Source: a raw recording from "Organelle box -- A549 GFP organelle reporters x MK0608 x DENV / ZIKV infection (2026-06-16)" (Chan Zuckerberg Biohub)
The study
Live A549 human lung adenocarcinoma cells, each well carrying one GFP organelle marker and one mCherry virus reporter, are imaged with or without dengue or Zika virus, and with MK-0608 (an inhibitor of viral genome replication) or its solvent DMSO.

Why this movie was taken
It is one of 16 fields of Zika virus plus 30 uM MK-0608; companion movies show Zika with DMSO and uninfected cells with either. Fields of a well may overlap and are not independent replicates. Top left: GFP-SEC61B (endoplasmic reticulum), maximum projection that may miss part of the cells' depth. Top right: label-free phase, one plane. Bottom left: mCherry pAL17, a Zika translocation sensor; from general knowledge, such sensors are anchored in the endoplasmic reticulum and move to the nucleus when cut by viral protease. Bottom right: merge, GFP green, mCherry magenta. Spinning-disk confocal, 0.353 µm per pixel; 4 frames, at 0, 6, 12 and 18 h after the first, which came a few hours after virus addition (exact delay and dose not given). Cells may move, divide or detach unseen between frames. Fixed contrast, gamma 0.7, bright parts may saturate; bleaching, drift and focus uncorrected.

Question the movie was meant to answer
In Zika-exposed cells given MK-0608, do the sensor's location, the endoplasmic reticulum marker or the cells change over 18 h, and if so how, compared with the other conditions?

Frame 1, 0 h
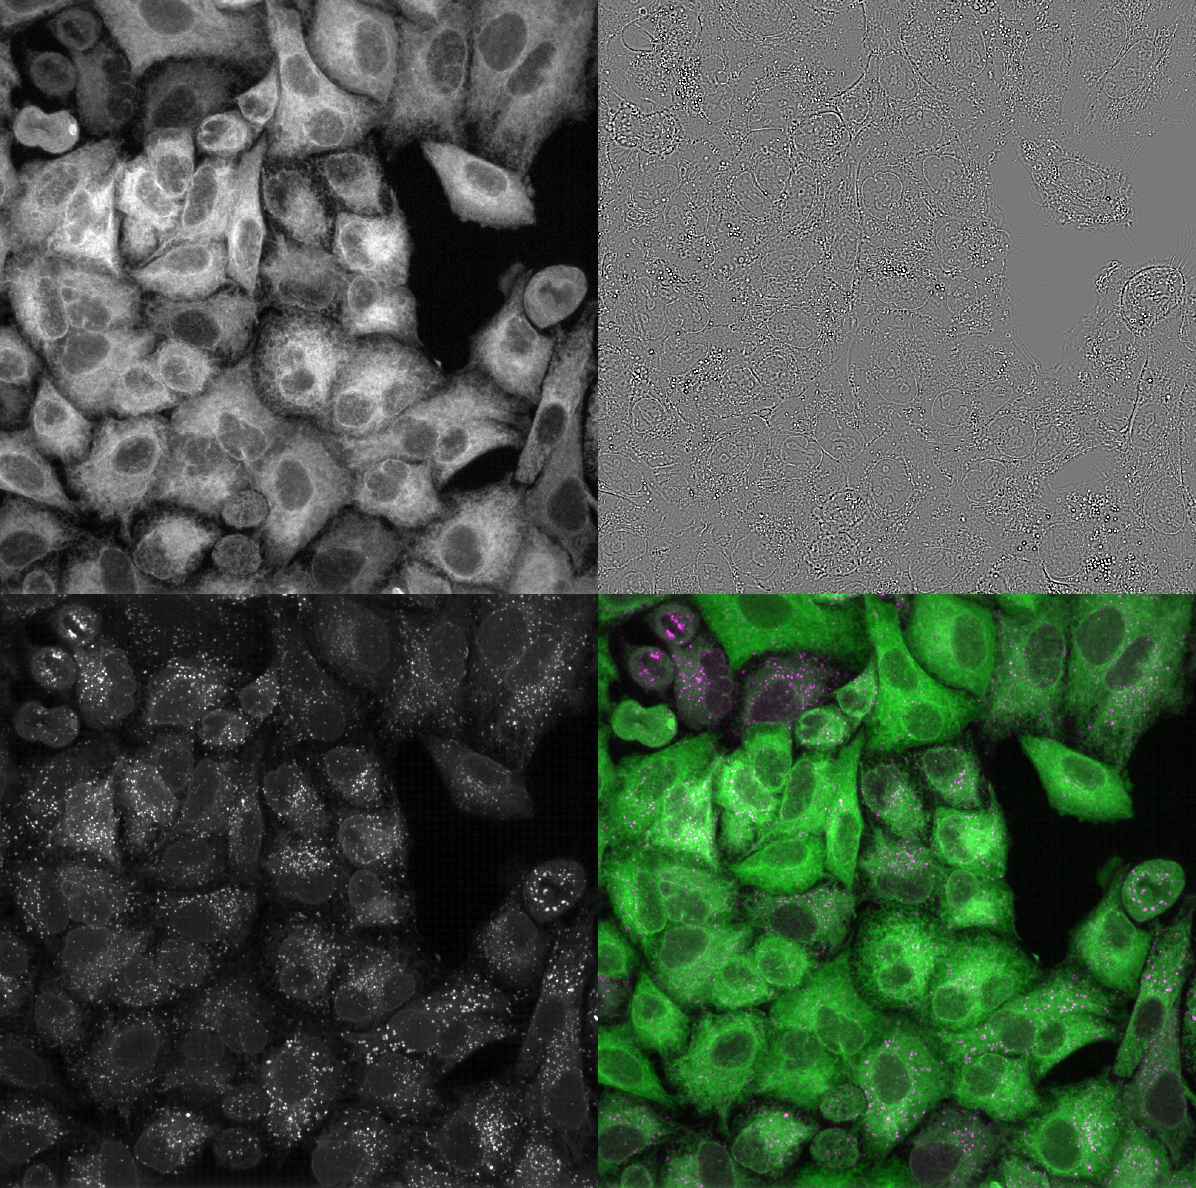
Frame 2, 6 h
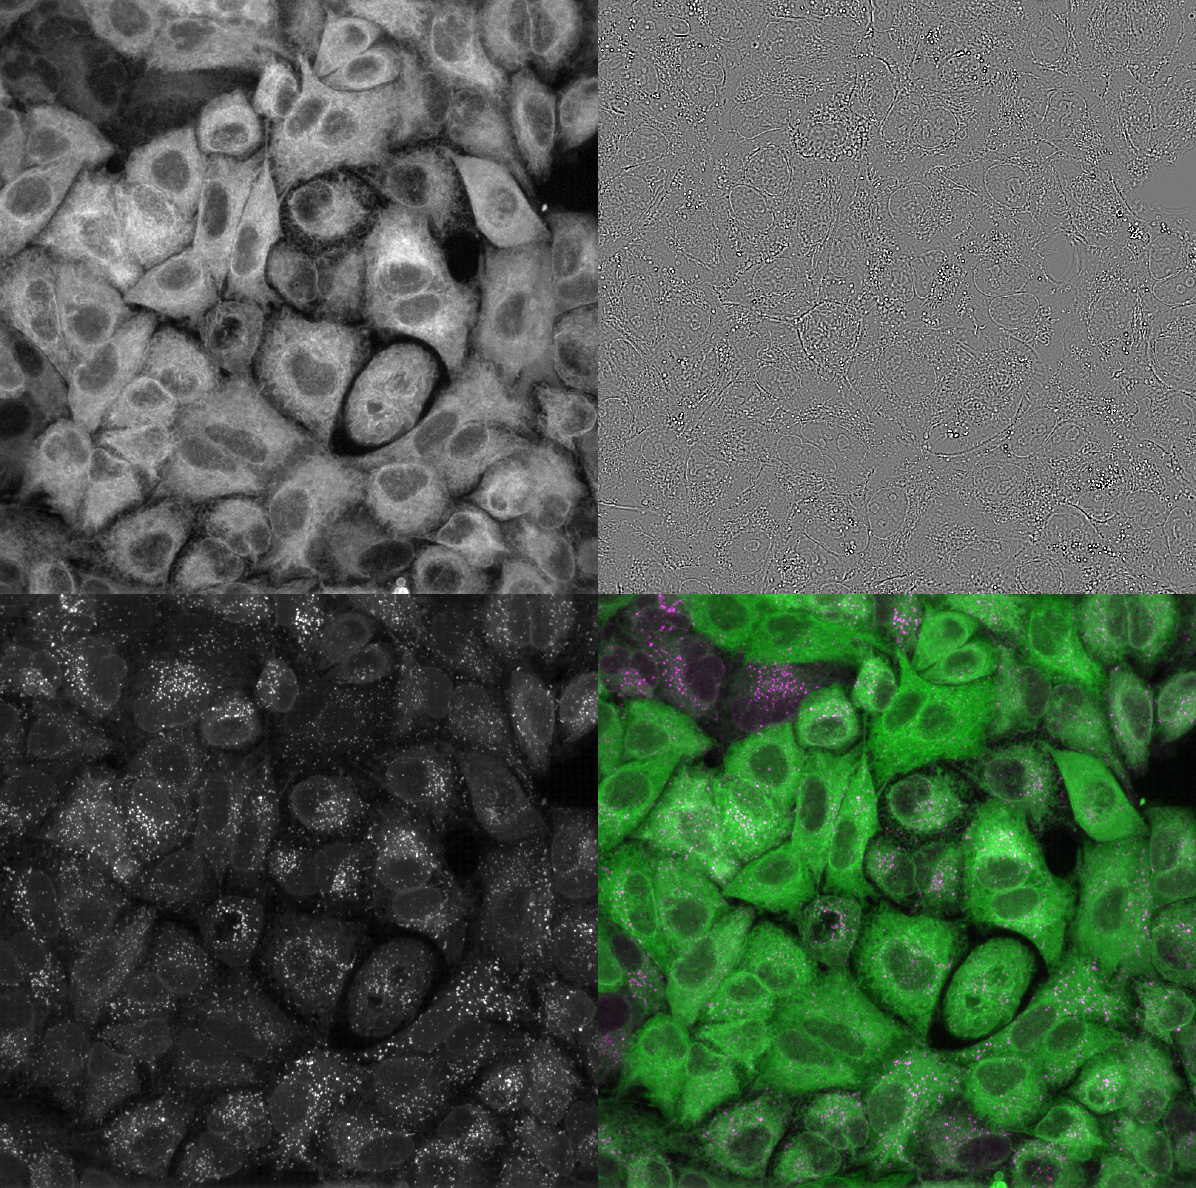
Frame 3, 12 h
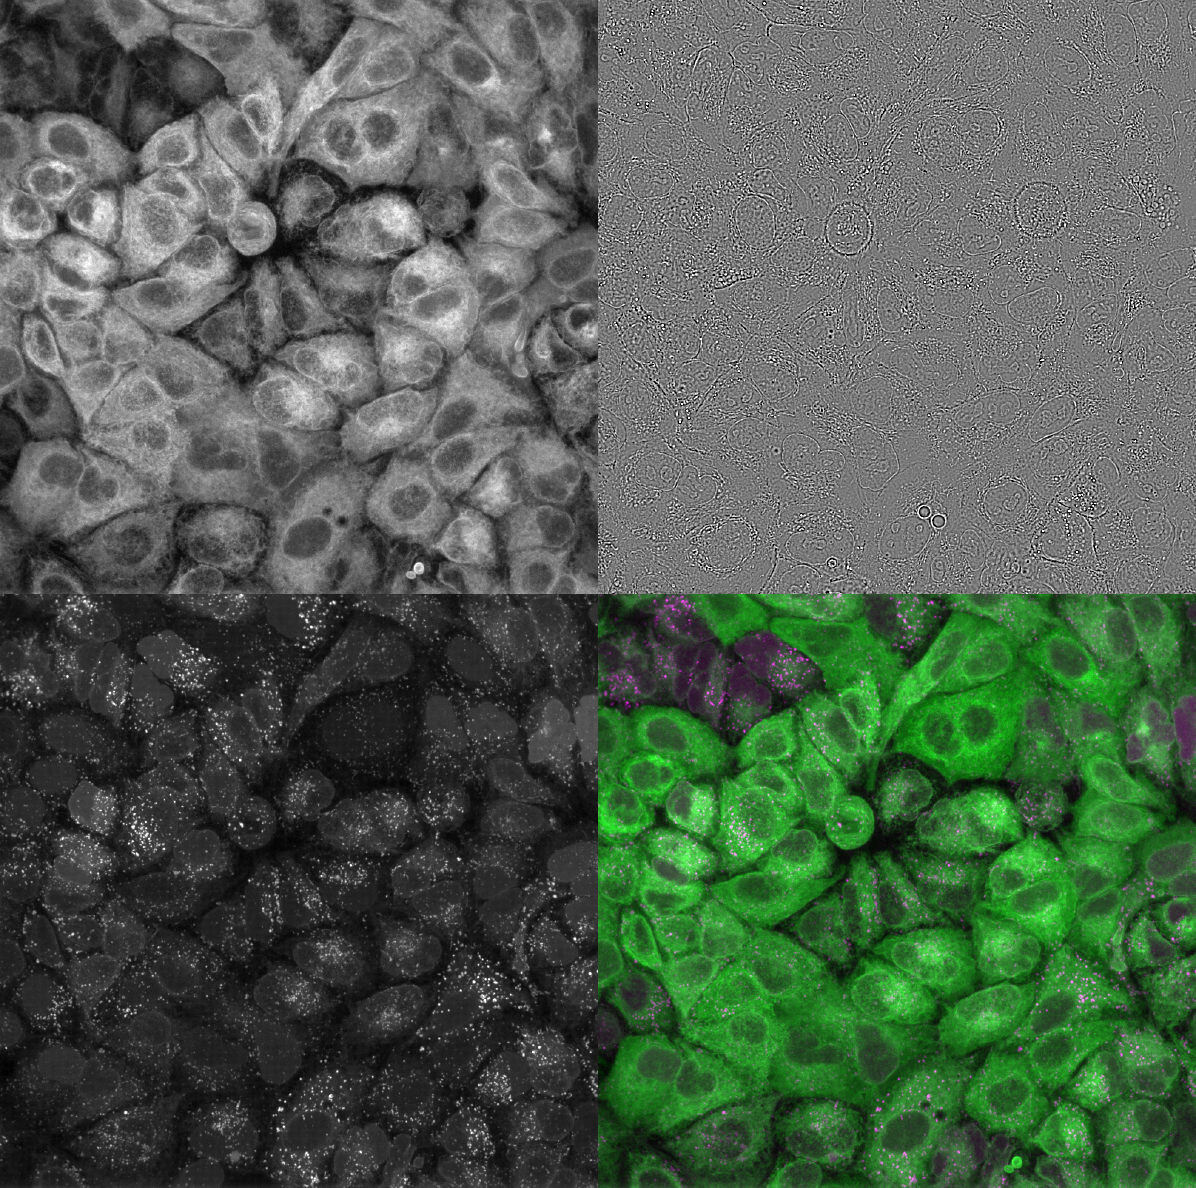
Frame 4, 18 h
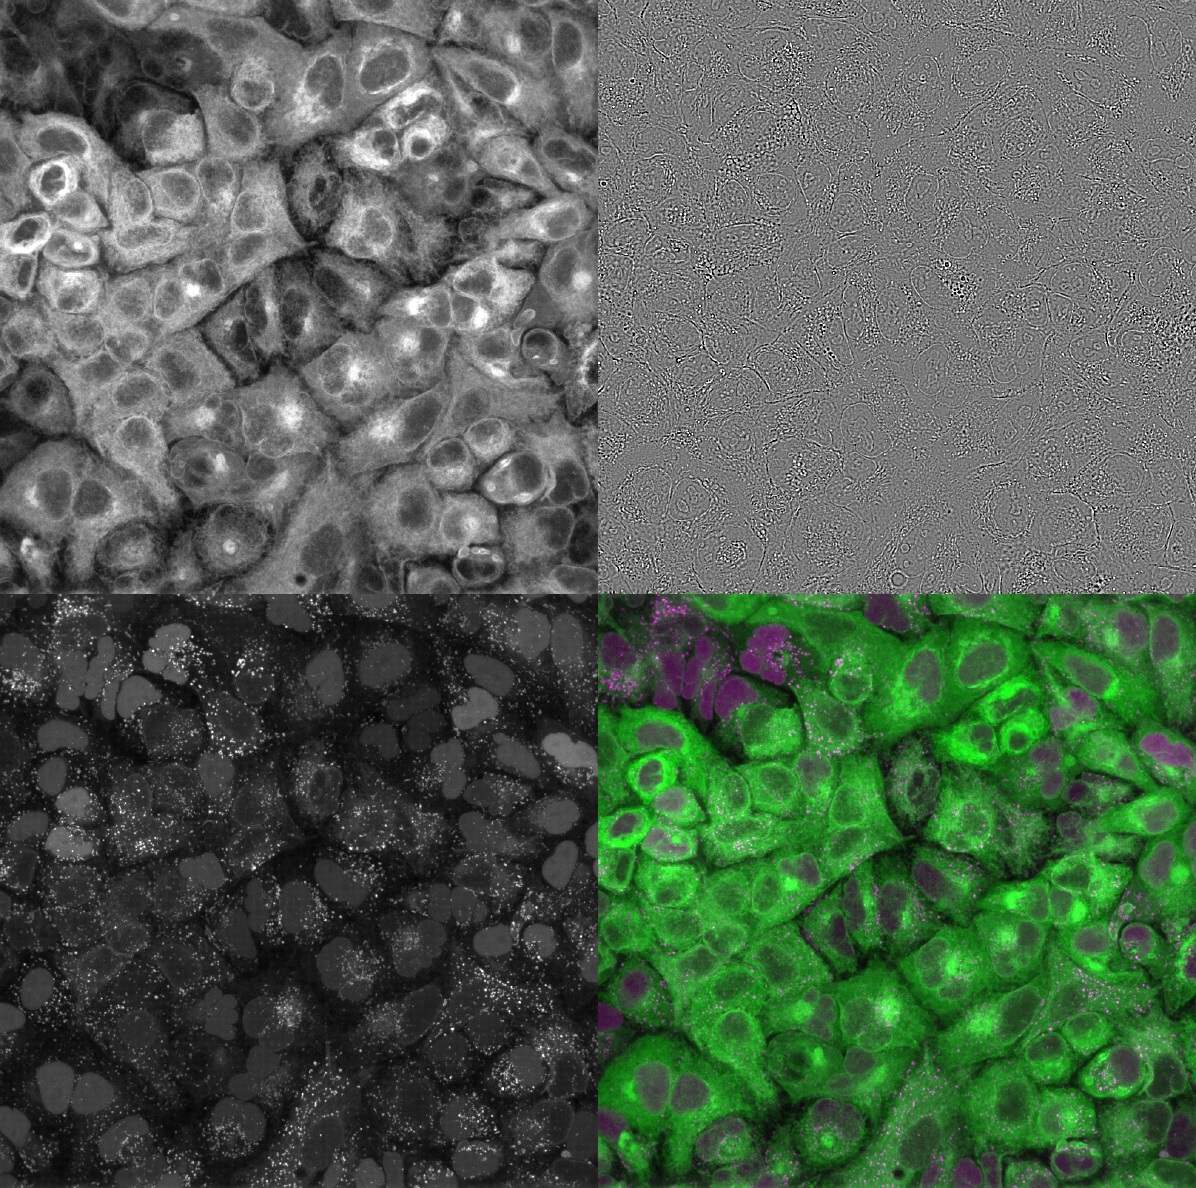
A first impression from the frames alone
Zika protease activity breaks through 30 uM MK-0608 after a delay. Seen: nuclei are dark or similar to cytoplasm at 0 and 6 h, a subset has diffuse mCherry at 12 h, and nearly half of the measurable nuclei do at 18 h, per the notes. Known: a polymerase block should limit protease to what incoming genomes can encode. Inference: replication was slowed rather than stopped, through weak drug activation in A549, high virus dose or drug loss. The continuing rise fits amplification better than a fixed input of protease, though slow accumulation of cleaved sensor could add to it.

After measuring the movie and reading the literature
Antiviral drug delays Zika sensor, not stops it
In human lung cells given Zika virus and an antiviral drug, a sensor of a viral enzyme still lights up many nuclei, but several hours later and more weakly than in a single comparison well without the drug.

The tests that would settle the cause, namely viral RNA, drug and virus doses, a protease block and replicate wells, cannot be run on these movies. What follows separates what is seen from what is inferred.

Seen: the Zika sensor should fill the nucleus once viral protease frees it. In the drug-treated field no bright smooth nuclei are detected at 0 or 6 h, 9 at 12 h and 39 at 18 h, out of roughly 90 by eye. A second field of the same well gives 0, 0, 4, 29. Two solvent-treated Zika fields give 0, 5, 28, 32 and 0, 1, 40, 44. Two uninfected fields, one with drug, give at most one per frame. Other cut-offs keep the pattern. Projection, bleaching, focus or display cannot easily explain a change confined to the infected wells.

Both drug fields lag both solvent fields, by 3 to 8 h depending on the pair and interpolation. The endoplasmic reticulum marker partly agrees: bright patches beside nuclei are seen at 18 h in both drug fields, earlier with solvent, and not in uninfected drug-treated cells. Counts support this clearly in one drug field (14 at 6 h to 72 at 18 h) and weakly in the other (13 to 39, after 29 at 0 h); a first index failed to separate drug-treated infection from no infection. Nuclear-to-cytoplasmic ratios are also lower with drug than with solvent at similar total signal (3.5 against 4.8-5.3). The drug well is thus later and weaker, not simply shifted in time.

Inferred: partial inhibition of replication is the best explanation (about 75%). The 5.7- to 7.1-fold rise between 12 and 18 h exceeds the roughly 1.5-fold of a constant release from the first frame, but a late constant release above a detection threshold could do the same. A lower effective virus input in the drug well remains possible (about 17%). The reader's 'breaks through' is not shown: nothing distinguishes a block that later fails from steady partial inhibition, and weak drug activation, drug loss and high dose are untested.

The record reports no result. The biology is in print: the same compound, as 7DMA, at doses including 30 uM, left Zika replicating in hepatocyte-like and Huh7 cells, and the authors say it only delays replication. In Vero cells inhibition of viral RNA was graded, though antigen was almost gone at 11 uM, which would predict stronger inhibition than seen here. What is left as new is a live sensor view in A549 with a rough lag: a useful caution against treating this arm as replication-free, not a new phenomenon.

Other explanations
1. Well difference (lower or later effective virus input, or density) with little drug effect: about 17%. For: one well per arm; main field near confluent. Against: D4_7, with gaps at first, behaves alike (foreground fraction only). Not excluded.
2. Protease from incoming genomes only, sensor accumulating: about 6%. For: a release starting late at a constant rate, with a detection threshold, could also give the 5.7-7.1 fold rise, so the steepness is not decisive; N/C is lower with drug. Against: N/C 3.5 and ER patches at 18 h.
3. Virus-independent leakage, drug effect, crowding or imaging artefact: about 2%. Against: uninfected wells with and without drug stay negative as they fill in.
4. True breakthrough through drug loss or late addition: a sub-case of partial inhibition that these data cannot separate; timing of drug addition is not in the record.

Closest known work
Nearest: PMC6300258 (opened, passages). 7DMA (= MK-0608; identity from general knowledge) at 10, 30 and 90 uM on Zika in hepatocyte-like cells and Huh7. Same: dose-dependent, incomplete inhibition; 'it only delays ZIKV replication'. Differs: RT-qPCR over days, other cells, no live sensor.
PMC4862633 (opened, passages): 7DMA on Zika in Vero; EC50 1.3-20 uM by assay; RNA down 1.7 log10 at 22 uM, 3.9 log10 at >=45 uM; but antigen almost completely blocked at 11 uM, which speaks for stronger inhibition than seen here. Differs: Vero, no single-cell time course.
PMC9640912 (opened, passages): ER-anchored flavivirus protease reporter, nuclear signal from ~8 h in dengue infection, rising with ER signal. Same kind of sensor; no polymerase inhibitor in the passages read.
PMC13288479 (abstract opening only): Zika replication vesicles cluster on one side of the nucleus in A549.
Left as new: only the live sensor view of partial inhibition in A549 and a rough lag.

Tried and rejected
Nuclei as dark holes in SEC61B: outlines fell on cell gaps and missed most nuclei; fractions discarded (it gave uninfected values up to 0.11 at N/C >1.25 at 0 h). First mCherry blob detector took punctum clusters for nuclei, with 6-24 false calls per uninfected frame; discarded. First ER patch index did not separate drug + Zika from uninfected: area fraction 0.057 and 0.058 at 18 h in D4, below its own 0 h values (0.073, 0.101), and p99/median 2.55 and 2.79 against 2.36 and 2.57 uninfected, while DMSO + Zika reached 4.6-4.9. The compact-patch count was tried after that and is therefore post hoc; its loose cut-off shows no rise in D4_7 (90, 68, 86, 79). Cells were not tracked across 6 h gaps. No A549 potency for MK-0608 was found.

